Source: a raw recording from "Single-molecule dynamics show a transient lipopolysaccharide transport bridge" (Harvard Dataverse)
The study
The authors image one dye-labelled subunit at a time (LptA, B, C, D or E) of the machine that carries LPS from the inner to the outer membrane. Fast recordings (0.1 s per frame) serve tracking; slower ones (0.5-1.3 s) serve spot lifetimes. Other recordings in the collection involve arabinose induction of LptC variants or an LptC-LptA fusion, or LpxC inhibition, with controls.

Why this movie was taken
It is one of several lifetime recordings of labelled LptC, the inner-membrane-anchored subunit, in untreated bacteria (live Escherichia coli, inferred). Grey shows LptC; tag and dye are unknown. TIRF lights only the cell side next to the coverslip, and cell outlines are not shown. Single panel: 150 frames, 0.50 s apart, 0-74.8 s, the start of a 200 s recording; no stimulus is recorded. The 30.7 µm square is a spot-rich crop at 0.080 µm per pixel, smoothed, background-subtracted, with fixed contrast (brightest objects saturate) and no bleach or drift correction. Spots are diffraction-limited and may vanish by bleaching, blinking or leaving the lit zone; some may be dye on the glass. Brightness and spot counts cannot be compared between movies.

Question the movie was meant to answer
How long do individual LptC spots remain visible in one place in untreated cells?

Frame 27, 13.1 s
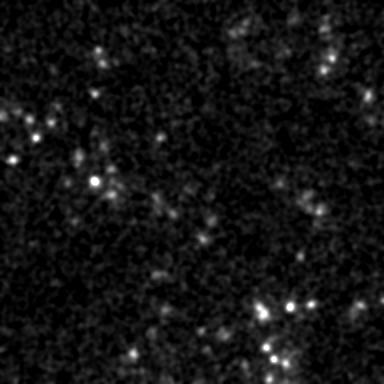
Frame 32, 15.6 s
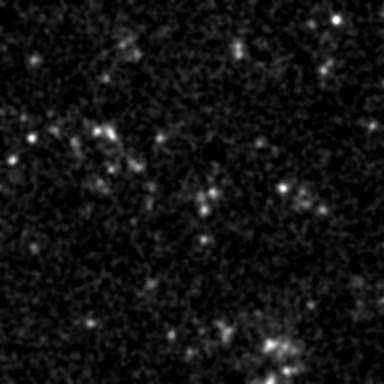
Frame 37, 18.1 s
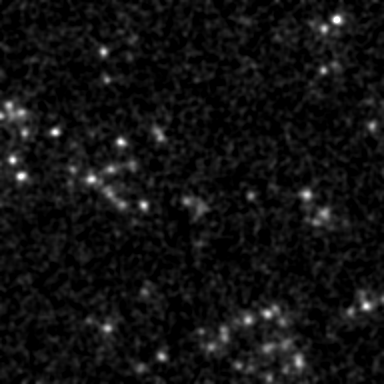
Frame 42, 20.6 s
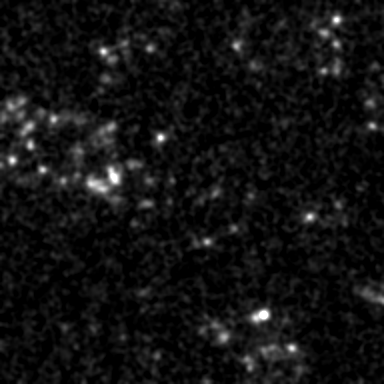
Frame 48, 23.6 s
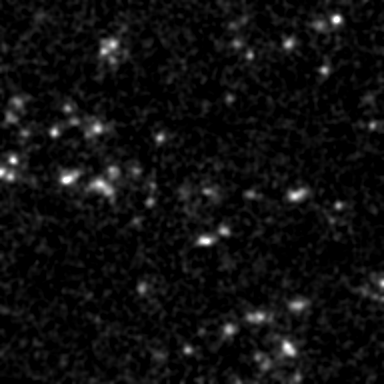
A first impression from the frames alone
One site lights up brightly again and again over about 55 s. Seen: a bright compact spot returns to essentially the same place (by eye within about 0.2-0.3 µm) at 12.6-13.1, 19.1, 25.6-26.1, 40.2, 61.7 and 68.3 s. In several views between, the place is empty or diffuse (14.6, 17.1, 51.7, 57.2 s). It is often among the brightest spots in the group, sometimes oval. The notes treated these as separate captures and did not link them. Established: an outer-membrane translocon barely moves, so it could in principle catch successive LptC molecules at a fixed address. Inference: this may be a reused docking site or a small cluster of translocons. Chance overlap in a dense group, or one blinking dye pair, could also do it.

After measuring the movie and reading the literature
Repeated flashes do not share one spot
In one 75-second movie, a place near the end of a bacterium-shaped patch lit up nine times, but the bright spots landed too far apart to be one reused LptC docking site; several nearby sites could not be ruled out.

The question was whether one place on a bacterium is a reused address for LptC, as a nearly still outer-membrane translocon holding successive partners would be.

The flashes exist: a small disc at (92,182) px turns bright nine times in 75 s. They do not share one address. At eight listed frames the spots lie up to 4.7 px (0.38 um) apart, rms 1.76 px; all 33 localisations from seven visits give 2.43 px. Planted fixed spots, chosen by the same rule at the visit frames in busy cells, scatter by 0.56-1.55 px in 14 conditions. Long-lived spots scatter by 0.5-0.8 px, so drift is excluded.

A second test agrees. Near-still tracks were counted within 1.5 px. The site has 2; four other points on the same rod have 1-3. Planting one reused point in that rod gave more than 2 in 78 of 80 runs. A single address is therefore disfavoured. Several points are not: three planted points 0.2 um apart gave 2 or fewer in 10 of 80 runs.

Two tests failed to help. Randomising track positions along the rod found no excess, but it detected a planted single point in only 12 of 24 runs. Sliding into or out of the end, suggested by the kymograph, was no more frequent than chance (6 of 9 visits, 6.2 expected). The cause of the flashes is thus inferred.

The most economical account is several LptC molecules moving, pausing and overlapping in one rod-shaped patch. Projections place the site at its end, adjacent points are visited 8-9 times, and the field's most visited place is about 8 px away. Free diffusion alone, with assumed settings, seldom gave as many visits except with four molecules.

Processing matters. Display clipping saturates the site region in 20 of 35 visit frames, so brightness and shape are weak evidence; smoothing and enlargement blur neighbours into one oval spot. The time projections were used only to find the rod. The first reader's sparse selection of frames made separate, differently placed spots look like returns; the 75 s excerpt limits the number of events.

Loose repeat visits occur in all five other movies. A field-wide excess of tight recurrence in six of six movies remains unexplained and may be blinking; it is not evidence about this place.

The source paper could not be opened. The nearest opened paper, PMC5147803, reports confined motion of TonB and FepA. Nothing new is left.

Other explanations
1. One fixed docking point holding successive LptC (about 3%). For: brief still tracks, e.g. frames 79-81, 120-124, 136-138 with rms 0.4-0.6 px; visit centres agree to 1.25 px rms. Against: those tracks lie up to about 2.6 px apart; scatter exceeds all planted controls; planted single point gives >2 close still tracks in 78 of 80 runs, here 2.

2. Several docking points within about 0.2-0.3 um, or a small translocon cluster (about 12%). For: separate brief pauses; 10 of 80 three-point plantings look like this. Against: 70 of 80 show more clustering than seen; nothing positively favours it. No LptD colour channel, so untestable here.

3. One blinking dye, on glass or in the cell (about 2%). Against: scatter too wide. No fixed-cell control available.

4. Two or more always-present blinking molecules near the cell end (about 8%). For: centres alternate. Not tested; needs fixed cells.

5. Overlap of unresolved molecules: contributes whatever the cause. Fits hit the 5-px width limit in many visit frames; two-lobed shape at frame 123.

6. Drift or splice: excluded by long-lived spots and absence of duplicate frames.

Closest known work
Nearest opened: PMC5147803 (passages): single-molecule tracking of TonB in the E. coli inner membrane (confined within about 0.27 um radius) and its outer-membrane partner FepA (0.18 um). Same: inner-membrane protein with outer-membrane partners, confined motion on a scale like the scatter here. Differs: other protein, millisecond-second scale; passages read do not mention site reuse.

PMC12498426 (passages): LptC in LptB2FGC, NMR in vitro, no tracking. PMC8727689 (passages): LPS-dependent bridge stability, biochemistry. PMC10842706 (source): could not be opened.

Left as new: nothing; the single-address claim fails and the loose repeat visits need no new mechanism.

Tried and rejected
Randomised along-rod positions of 30 near-still tracks reached the site's clustering in 100, 99 and 68% of trials at 1.5, 2.5 and 4 px (all 37 tracks: 74, 81, 27%). I no longer use this as refutation: with planted single points the test reached P<0.05 in 12/24, 4/24 and 0/24 runs, and with three points in 0/24. Planted counts replace it.

Sliding into and out of the end: seemed visible in a kymograph, but not above time-shifted chance (6 of 9 vs 6.2). Dropped.

Went against my reading: field-wide tight recurrence exceeds a local shuffle in 6 of 6 movies (main 114 pairs vs 28 +/- 5 within 1.5 px). Blinking, tracking gaps and a shuffle that blurs cell shape could cause it; untested. The strongest main case, (245.5,21.4), has 7 episodes of similar brightness (44-55), compatible with one dim blinking object but not proven. So reuse elsewhere in the field is not ruled out.

Windowed centroids and Gaussian fits were unreliable in crowds; peak interpolation checked with planted spots was used. Scatter at automatic hot sites includes crowding. The full 200 s was unavailable.

